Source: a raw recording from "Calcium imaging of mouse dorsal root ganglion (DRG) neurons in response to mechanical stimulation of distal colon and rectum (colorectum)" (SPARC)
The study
The authors keep mouse DRGs connected to the distal colon and rectum ex vivo in warm Krebs solution, stimulate the colorectum mechanically (distension, mucosal shear) and chemically, and map responding neurons across thoracolumbar and lumbosacral ganglia.

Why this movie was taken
One of many recordings in a systematic collection, not chosen for what it shows. L6 ganglion, male mouse, 14.5 weeks, saline group. VGLUT2 sensory neurons express GCaMP6f (brighter when calcium rises); widefield. The file name indicates mucosal shear, fluid flow along the colorectal lining (20-30 ml/min in the record); onset times are not recorded. Only a small share of a ganglion's neurons serve the colon. Top: fluorescence as deposited, reduced in size. Bottom: same field, aligned, each spot's rise over baseline relative to its surroundings (black none, white 4%), lightly smoothed; it hides field-wide changes and can light up with focus shifts, movement or debris. Rings or crescents there during tissue shifts are probably dust. 174 frames, one in 13 of 2255, so brief events can be missed; no time stamps (complete recordings in this series last about 30-35 s). Scale unknown.

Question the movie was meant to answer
Do any neurons in this ganglion change calcium during the recording, which ones, and when?

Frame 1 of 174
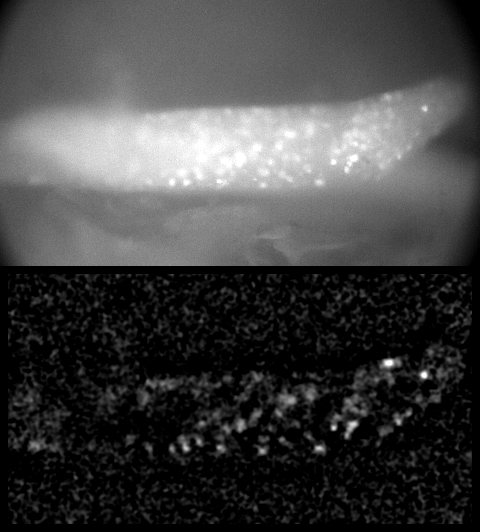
This L6 dorsal root ganglion holds the cell bodies of sensory neurons, which show as packed round spots through its middle and tapered end. The smoother, soma-poor stretch at the other end is probably axon bundle, or ganglion lying out of focus. Each neuron is pseudounipolar: one branch of its axon runs to a peripheral target and the other to the spinal cord. L6 neurons that serve the colorectum typically reach it through the pelvic nerve, but they are few among neurons supplying other tissues.

Fluid shear should deform the mucosa and open mechanosensitive channels in some endings, directly or through signals from the epithelium. Spikes that invade the soma open voltage-gated calcium channels, and GCaMP6f brightens as calcium binds it. A responding soma should therefore rise on its own and then decay, probably within a second or so after a short burst.

For now the neurons give a resting picture. Their unequal brightness reflects GCaMP expression, resting calcium and depth together, so a bright soma is not necessarily an active one. Many somata already sit slightly above baseline, most strongly two near the tapered tip and a cluster below them. Such a widespread excess in the first frame fits early bleaching or a small focus difference better than shared firing, though activity in individual cells cannot be excluded.

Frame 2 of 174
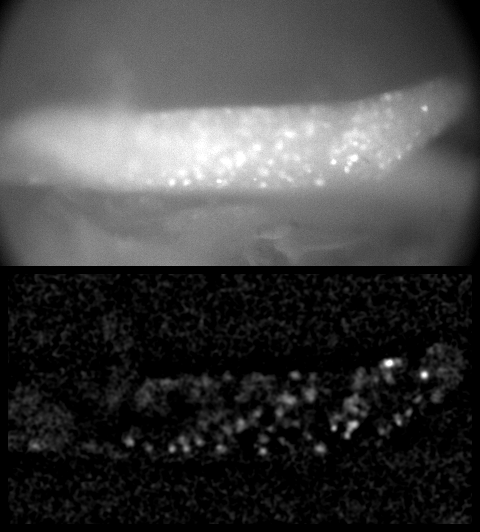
No neuron shows a convincing new calcium response in this interval. The two somata near the tapered tip and the cluster below them stay above baseline, and most of the fainter somata along the lower margin keep their places too. If this recording has the usual length, only about 0.2 s has passed. GCaMP6f signals in a soma can outlast that, so persistence alone cannot separate a lingering calcium rise from slow bleaching or a small focus offset.

Two somata stand out slightly more than before: one at the lower margin, near the soma-poor end, and one on the upper margin of the middle region. Both rises are small. Somata that looked broken or ring-like in the first frame are now rounder, so a slight settling of the tissue could explain the difference as well as firing could. Either cell would need to keep rising while its neighbours stay flat to count as a responder.

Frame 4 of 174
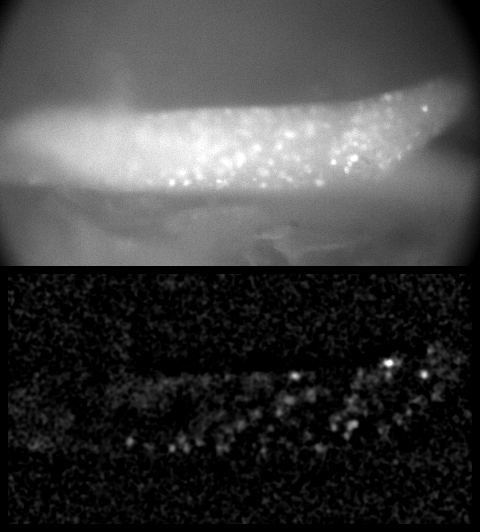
One neuron on the upper margin of the middle region is becoming the first candidate responder. Its soma brightens over both steps, while most somata around it sink toward baseline. Bleaching would lower it along with its neighbours, so a small calcium rise from a few spikes is plausible. The change is still only a few percent, though, and the cell sits at the ganglion's edge, where a slight tilt or focus shift could brighten one soma as others dim.

The shared decline, over roughly 0.4 s if the recording has the usual length, supports the earlier reading that the widespread starting excess was mostly bleaching or focus settling. The soma on the upper margin near the tapered tip stays high as its neighbour closer to the tip fades, so it may hold raised calcium, but its onset was not captured. The lower-margin soma near the soma-poor end has not kept rising, which weakens it as a candidate. Nothing yet ties any of these cells to colorectal shear.

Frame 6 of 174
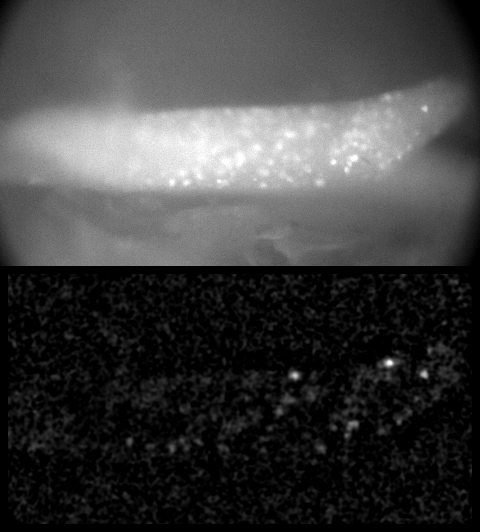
The neuron on the upper margin of the middle region holds its small calcium rise while the cells around it keep settling, so it is now a stronger candidate. Its signal stays level or climbs slightly over both steps, as the cluster below the tapered tip and the lower-margin somata all fade. If its calcium is really raised, a plateau lasting about 0.8 s since it first stood out (assuming the usual recording length) would fit a few continuing spikes or slow calcium clearance from a large soma. Its place at the tissue edge still leaves a slight tilt or focus change possible.

The upper-margin soma near the tapered tip remains high but is no longer rising, and its neighbour closer to the tip continues to dim. Both probably started the recording elevated, whether from earlier firing or unbleached baseline. No other neuron has begun to respond, and shear onset is unknown, so spontaneous activity would look the same here.

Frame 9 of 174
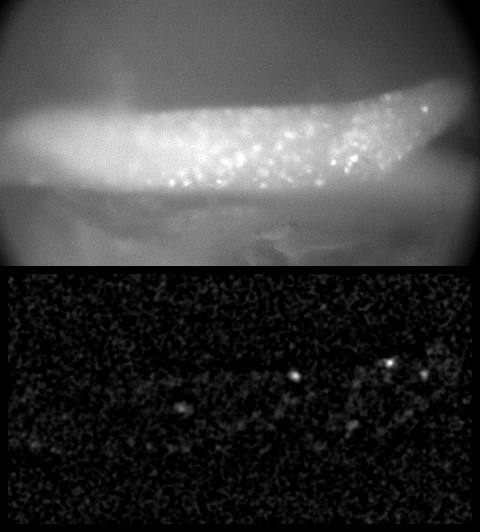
A second neuron has probably begun a calcium rise, this one inside the ganglion where the packed somata give way to the soma-poor end. Its signal emerges just after the previous frame, strengthens over the next step and then levels off, all within about 0.6 s if the recording has the usual length. Its neighbours keep sinking toward baseline, so shared settling does not explain it. The whole field jumps very slightly over the same steps, which makes the onset less secure; a sideways shift that small should barely alter a spot in such even tissue, but a focus change accompanying it could. The signal is broad and faint with no crisp soma in the raw fluorescence, so the cell is probably deep, its light scattered by overlying tissue, and its true calcium change may be larger than it looks.

The upper-margin neuron of the middle region still holds its plateau, so continued low-rate firing now seems more plausible than one brief burst. The two cells starting at different times argues against a single synchronous volley, but does not show whether shear drives either.

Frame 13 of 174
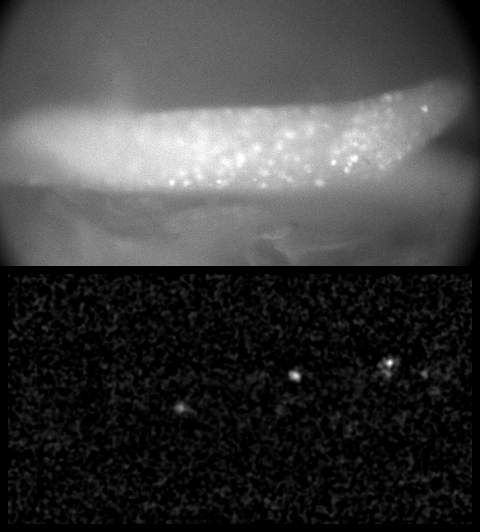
Calcium probably stays raised in a few neurons while the rest of the ganglion finishes settling. The upper-margin neuron of the middle region holds its level, as does the deep one near the soma-poor end. The first has now been up for about 2 s if the recording has the usual length. One short burst should have begun to decay by now, so repeated low-rate spiking or slow calcium clearance fits better, though a lasting focus offset could also hold a steady excess.

The cluster below the tapered tip has faded almost to background and the soma closest to the tip keeps dimming, as bleaching or settling predicts. The neighbouring upper-margin soma does not follow them, so unbleached baseline alone now explains it less well. Just beneath it a fainter patch gradually strengthens, perhaps an adjacent soma beginning to respond. Scattered light or a slight local movement could do the same, so it remains tentative.

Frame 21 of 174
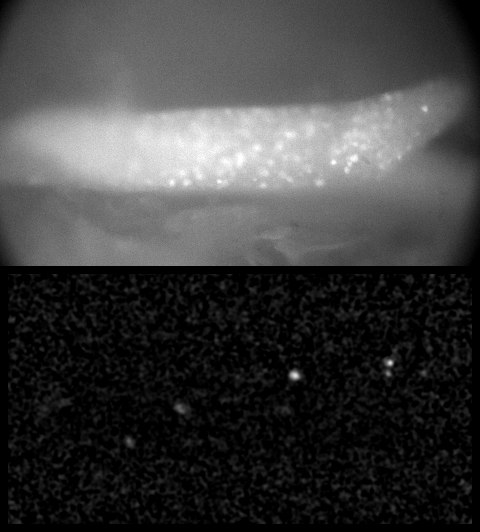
A third neuron may be starting a calcium rise, near the lower margin of the soma-poor end. Its signal is absent until the last two sampled frames, where it emerges and strengthens, so the onset takes a few tenths of a second at the usual recording length. It lies where the lower-margin soma stood out slightly at the very start, so the same cell may be rising a second time. The raw fluorescence shows no crisp soma there, so a deep cell is plausible. A faint, spread-out patch also appears farther along the presumed axon bundle at nearly the same time. It has no cell-like shape, and it raises the possibility that this end of the tissue shifted slightly.

The upper-margin neuron of the middle region has stayed up for about 3.5 s without decaying, so any calcium rise there probably needs sustained spiking. The first deep cell persists but dims slightly, perhaps as its firing slows. Near the tapered tip, the patch under the upper-margin soma has not kept strengthening as I suggested. It stands out as the haze around it clears, so it may be a separate soma, but not a new responder.

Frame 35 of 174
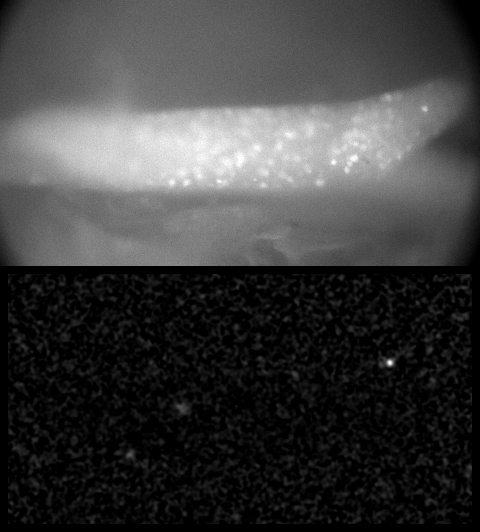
The upper-margin neuron of the middle region is probably clearing most of a calcium transient. Its signal surges to a peak about 0.5 s after the previous frame, then falls over about 2 s at the usual recording length to a small remainder. Spiking has probably slowed or stopped, letting membrane and ER pumps and mitochondria clear calcium faster than it enters. The upper-margin soma near the tapered tip stays up meanwhile, so this decay is not shared settling. The cell's solitary rise, several-second plateau and steep fall make it the best candidate so far, although a slow local focus drift at the edge could still mimic this.

The first deep cell persists, weakening slightly at the end, so any firing there outlasts the other's.

The third neuron I proposed fades in place within about a second, as a brief calcium transient would. A separate faint spot appears a little farther out, at the tissue's lower edge, as the first one goes. Nothing is seen travelling between them, so these may be two deep cells, but with no resolved soma at either place drifting material cannot be excluded. The patch beneath the near-tip soma has also faded.

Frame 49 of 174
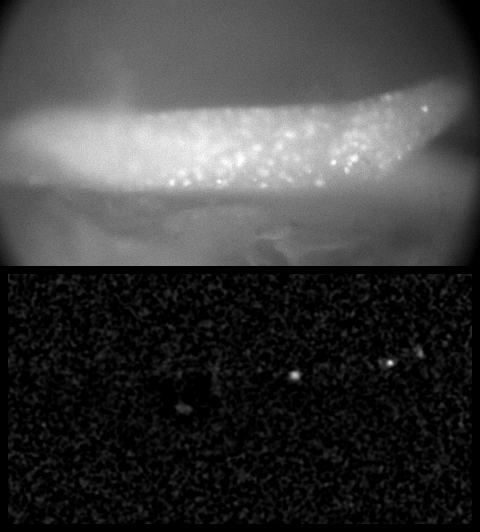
The upper-margin neuron of the middle region is probably firing again. Its soma had fallen most of the way to background, then flickers faintly, and over roughly the last second (at the usual recording length) climbs to its clearest signal of this interval, fastest in the final steps. A second rise in the same cell fits renewed spiking reopening voltage-gated calcium channels after much of the first load was cleared. Repeated bouts could reflect intermittent endings or spontaneous discharge, and shear onset is still unknown.

A broad, soft shadow about 1% deep drifts up across the first deep cell at the same time, while the ganglion itself stays in register, so something out of focus is probably passing through the light path. It flattens the deep cell's signal, which I would not read as changed firing. The shadow never reaches the upper-margin neuron, and that neuron's return began as the shadow was only forming, which favours calcium.

An elongated signal also emerges at the upper edge nearer the tip within the last second, as the middle neuron climbs. The raw fluorescence shows no soma there, so a deep cell, or a speck moving off or onto the tissue, are both possible. The upper-margin soma near the tip stays up, somewhat weaker.

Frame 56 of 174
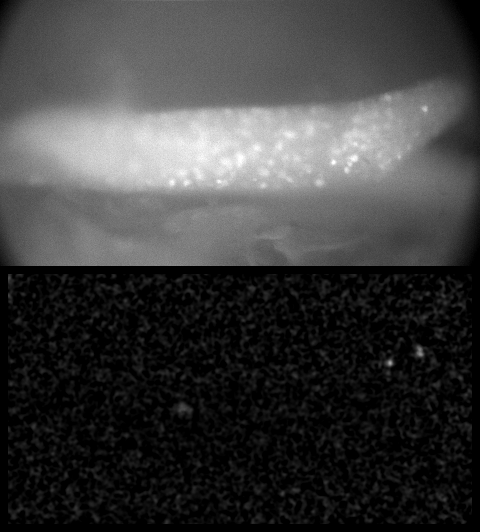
The upper-margin neuron of the middle region is probably clearing its second calcium load. Its signal holds for one step, then falls to near background in about 1 s at the usual recording length, as expected if spiking stopped and pumps took over. This episode lacks the first one's long plateau, so it would be a shorter bout of firing. The shadow over the first deep cell drifts off during the same steps, but it lies well away from this neuron and the tissue stays in register, so the shared timing is probably coincidental. A faint tail in the soma outlasts the shadow.

The first deep cell's signal regains a rounder shape as the shadow goes, so its flattening was indeed optical rather than changed firing.

The upper-margin soma near the tip gradually dims, probably through slower spiking or focus drift. The elongated signal nearer the tip rises a little further and then holds. The tissue is not shifting enough to produce it, so a blurred cell at the margin with sustained calcium is possible, as is a speck lodged there; no soma is resolved to decide. The patch beneath the near-tip soma reappears only briefly.

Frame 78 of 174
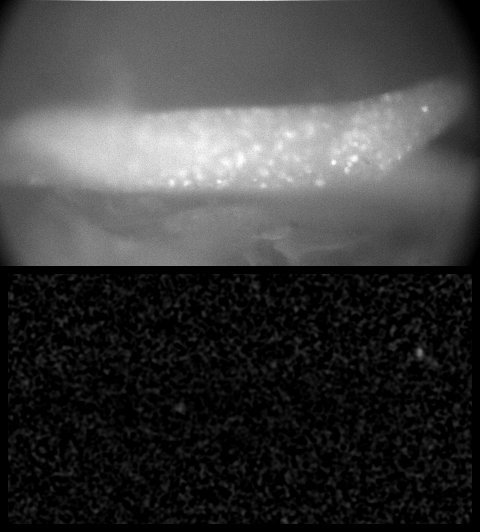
The soma on the upper margin near the tapered tip is probably finishing a long calcium elevation. It fades in uneven steps, with partial recoveries, over about 3 s at the usual recording length and then stays at background for the rest of the interval. Having been up since the first frame, for about 13 s, it would have needed sustained firing that has now slowed enough for pumps to clear the calcium; the partial recoveries would fit a few late spikes. The other somata around it hold their brightness and sharpness meanwhile, which makes a slow focus drift less likely, although no onset was captured.

The first deep cell holds for most of the interval and fades slightly by its end, without the near-tip soma's return to background. The upper-margin neuron of the middle region loses its faint tail and then stays at background, so no third bout follows here.

The elongated signal nearer the tip keeps its place, its shape and nearly all its strength. That persistence fits a fixed structure, either a blurred soma with sustained calcium or something lodged at the margin, better than passing movement. No new neuron convincingly responds.

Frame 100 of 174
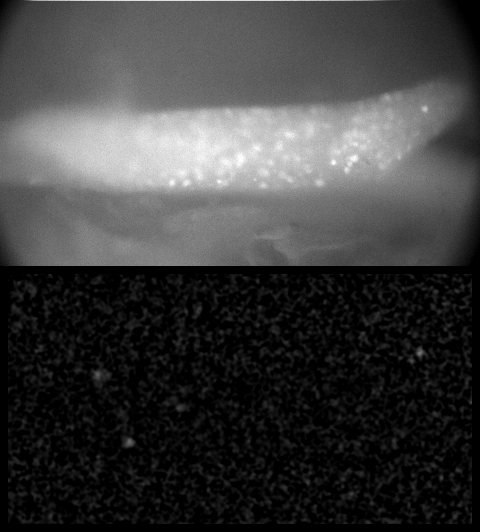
A neuron within the lower part of the soma-poor end may be producing another short calcium transient. Its compact signal climbs late in the interval, over about 0.7 s at the usual recording length, then dims over the next 0.6 s without moving. It lies exactly where the third neuron I proposed had brightened and faded earlier, so this is probably one fixed cell active more than once. That time course would fit a brief burst of spikes followed by calcium clearance, unlike the long plateau in the upper-margin neuron, which stays at background here. No soma is resolved at this spot in the raw fluorescence, so the cell would have to be deep.

A broader patch on the upper edge of the same end rises with it, strengthens and then eases. The field shows no measurable shift at this time, so movement is a poor explanation for the pair. Two deep cells could share an input, but the upper patch is too diffuse to call a cell. Neither can be tied to shear.

The first deep cell stays weakly raised, flickering near the noise. The signal nearer the tip keeps its place, so it is more likely a fixed structure than passing debris.

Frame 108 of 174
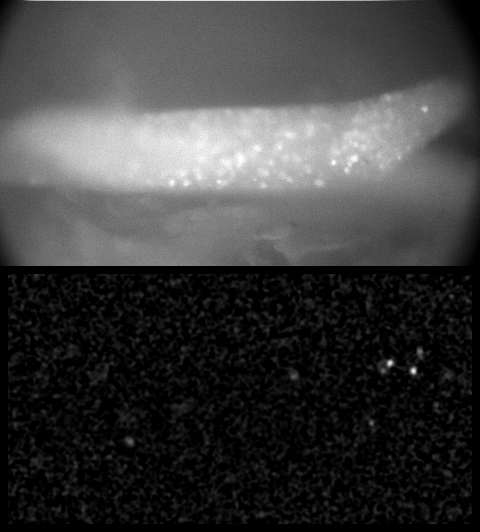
Neurons in the tapered end and on the upper margin are starting calcium rises one after another, the clearest cluster of onsets so far. A cell toward the tip that had been silent emerges first. About 0.4 s later, at the usual recording length, the near-tip upper-margin soma follows, its second elevation since its long early one faded. Both climb steadily to the end of the interval, the second to about 4% above its resting level. Such a ramp fits repeated spikes loading the somata faster than pumps clear them. A weaker neighbour just beside the near-tip soma rises too, and in the last two frames the upper-margin neuron of the middle region begins a third bout. Fainter spots also appear at the extreme tip and in the lower tapered end.

A shared input such as shear could recruit them together. The whole field shifts very slightly at the outset, far too little to produce rises of several percent, and the other somata keep their brightness and sharpness, so a regional focus change is unlikely.

At the soma-poor end, the compact spot brightens again before dimming, so the single short transient I proposed was too simple. The broad patch above it fades away, and the first deep cell sinks into the noise after a slight rise.

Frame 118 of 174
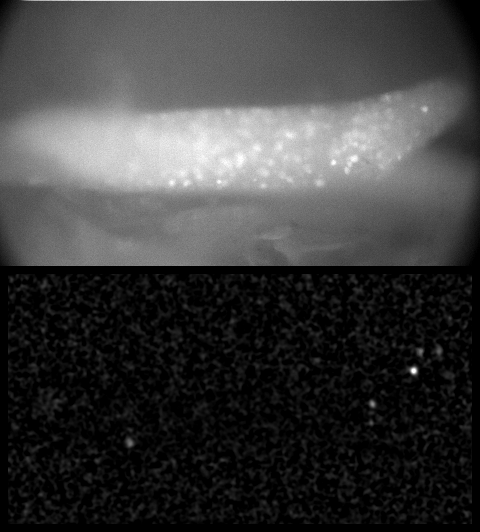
The neurons toward the tapered tip are now parting ways, which argues for separate calcium transients over one regional focus shift. The one closer to the tip stays strongly raised throughout, about 3 s after its onset, so its spiking probably keeps calcium entry matched to clearance. The near-tip upper-margin soma holds for one step, then falls to background over roughly 1 s, as expected once firing stops and pumps dominate. Its weaker neighbour lingers slightly longer before fading too, so it may be another briefly active soma.

The upper-margin neuron of the middle region completes a third, smaller bout: it peaks twice within about a second, reaching about 2.5% above rest, and is nearly back to background at the end. Two further signals run their course in the lower part of the tapered end. One peaks early and then declines; a second emerges just above it and persists. A faint one near the extreme tip rises and fades, and another starts on the upper edge there as the interval closes. Staggered recruitment by a common input such as shear now looks plausible, since most other somata stay flat and the tissue hardly moves.

The compact spot at the soma-poor end disappears and returns in place, as a deep cell firing in short bursts would.

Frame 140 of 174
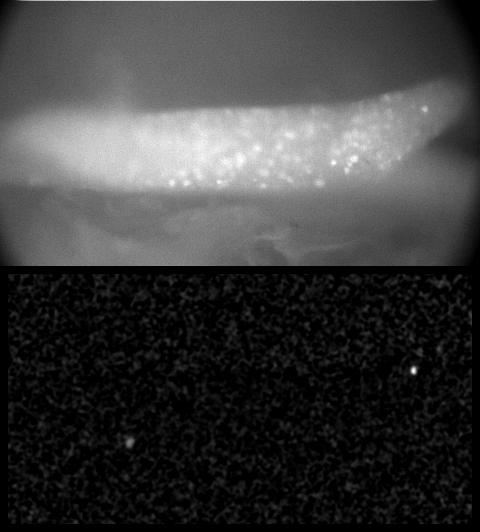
The neuron closer to the tip is probably still firing: its soma stays strongly raised for the whole interval, 6 to 7% above rest at most and about 7 s since its onset at the usual recording length. GCaMP6f would probably have dimmed within a second or so of a short burst, so ongoing spikes must keep calcium entry near clearance. That would suit a slowly adapting ending under continued shear, but spontaneous discharge would look similar. A lasting focus offset is less likely, because the bright soma next to it does not change with it.

The upper of the two signals in the lower tapered end dips, recovers once and then fades, most of it gone in about 1.7 s, so the persistence I noted was brief; it fits firing that stopped while pumps cleared calcium. Toward the upper margin beside the sustained neuron, the elongated signal weakens slowly. Another signal nearer the tip fades, returns more strongly for about 2 s and fades again, which intermittent spiking could explain.

The compact spot at the soma-poor end vanishes for about a second, then returns in place and strengthens twice. Repeated rises at one fixed site suit a deep, bursting cell better than movement, though no soma is resolved there.

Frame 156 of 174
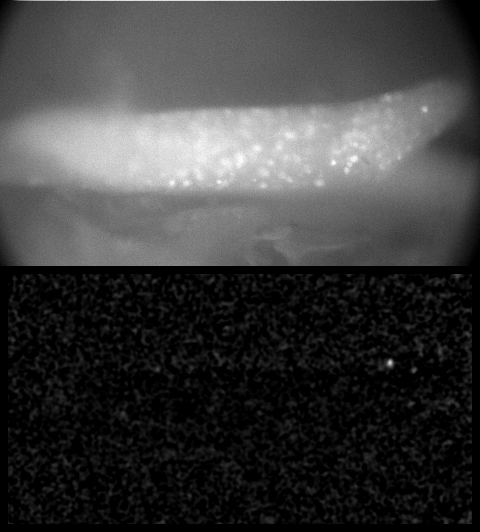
The neuron closer to the tip is probably clearing its long calcium load. Its soma dims in steps to a small remainder about 1.5 s into this interval at the usual recording length, between 8 and 9 s after onset. Slowing spikes would let pumps and mitochondria outpace calcium entry. It then recovers only weakly, perhaps with a few further spikes.

The near-tip upper-margin soma, a little farther from the tip, starts rising alongside that recovery and climbs for about 1 s to near 4% above rest. This is the cell that was raised at the start and again when the tapered end became active, so it is now in its third elevation. It coincides with a visible cell body, and a new burst is plausible.

Focus change does not explain these events well: sharpness in the tapered end stays constant, and one cell falls while another close by rises. The compact spot at the soma-poor end reaches its peak after the sustained neuron has begun to dim, and only then fades, so the two are not locked together either. A shared input ending could account for both declines, but shear offset is unknown.

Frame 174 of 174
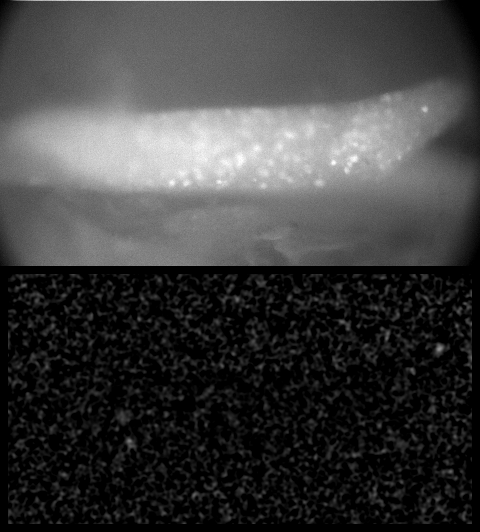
The near-tip upper-margin soma completes what is probably its third calcium transient. Its signal strengthens to nearly 5% above rest, holds for about 1 s at the usual recording length, then drops sharply and is lost in background over roughly another second. Once firing stops, pumps and mitochondria would clear calcium at about this pace. It passes the test of holding and decaying on its own: the signal stays on a visible cell body and falls while neighbours persist, which argues against one regional focus shift.

The formerly sustained neuron closer to the tip stays weakly raised for most of the interval and fades only near the end, perhaps with sparse residual firing. A signal on the upper edge near the tip also remains up, varying in strength, and another small spot flares briefly below the sustained cell. At the soma-poor end a diffuse patch returns, and the compact spot brightens again in the last few tenths of a second, too late to follow.

Overall, a few neurons probably changed calcium at separate times: the near-tip upper-margin cell and the middle upper-margin cell, each three times, and the sustained cell near the tip once. Less secure signals joined them in the tapered end. Without shear timing, this recording alone cannot identify any as a colorectal afferent.

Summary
L6 DRG neurons carry signals from pelvic and other tissues. Spikes that reach the soma admit calcium, which brightens GCaMP6f until pumps and mitochondria clear it. Times assume a 32-s recording. For the first 2 s most somata settled from a shared starting excess, probably bleaching or focus. The upper-margin cell of the middle region was raised from about 0.5 to 6 s, again from about 8 to 10 s, and more weakly from about 20 to 22 s. A fainter, deep signal near the soma-poor end began at about 1 s, during a slight field shift, and weakened slowly.

The upper-margin soma near the tip was raised from the start until about 13 s, again from about 19 to 21 s, and again from about 28 to 31 s. From about 18.5 to 22 s several sites in the tapered end rose one after another; one, closer to the tip, stayed up until about 27 s and weakly beyond. A compact spot at the soma-poor end rose repeatedly in place. Most neurons showed no separate response.

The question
Yes, for a few neurons. The middle upper-margin cell rose three times (frames 2–35, 44–56 and 107–118), by about 6, 4 and 2.5% in the raw fluorescence. The near-tip upper-margin soma was raised in frames 1–72, 103–114 and 151–168. The cell closer to the tip was raised in frames 101–148, by up to 7%, although it lies beside the brightest soma there and has no distinct body of its own. Two signals in the lower tapered end (about 105–128) are weaker but probably real. Sideways movement would change the three main sites by roughly 1% at most, and most other somata stay flat after the early settling. The deep signal and the compact spot are less secure, and the elongated signal at the upper edge (46 to about 155) remains unexplained.

Shear timing is unknown, so this recording alone cannot name a colorectal afferent. In another recording of the same field, probably graded distension, the three main sites, the two in the lower tapered end and the deep site also rise, several of them in shared steps about 5 s apart. That makes them likely colorectal neurons; in earlier work with this preparation some L6 colorectal afferents answered both stimuli (muscular-mucosal, about 18%) [PMC6513768].

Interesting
1. The middle upper-margin cell and the near-tip soma each rise three times. This could mean bursting, spontaneous discharge or an ending driven intermittently. I am fairly sure the signals recur, less sure what drives them. Repeat recordings with and without flow, then with pelvic nerve block, would test this. Tetrodotoxin alone might not, since most colorectal DRG neurons carry the resistant channel NaV1.8 [PMC6513768].

2. Several sites are recruited within about 2 s near 19 to 20 s, then part ways: most fade within about 4 s while one lasts about 8 s. A shared input, perhaps shear, to rapidly and slowly adapting neurons could do this. Focus drift is unlikely because neighbours stay flat. Confidence is moderate for a common input, low for shear. Repeated timed shear would separate the possibilities.

3. A weak patch beside the near-tip soma rises with it near 19 s, and a different weak patch lay just below that soma in the first 10 s. They sit in two distinct places, so simple scatter from the soma is not the whole explanation; separate small or deeper cells with similar input are likelier. Coupling through satellite glia is possible, but dye coupling was absent in young adult mice (3 months) and appeared only in older ones [PMC9916822]. Optical sectioning would help decide.

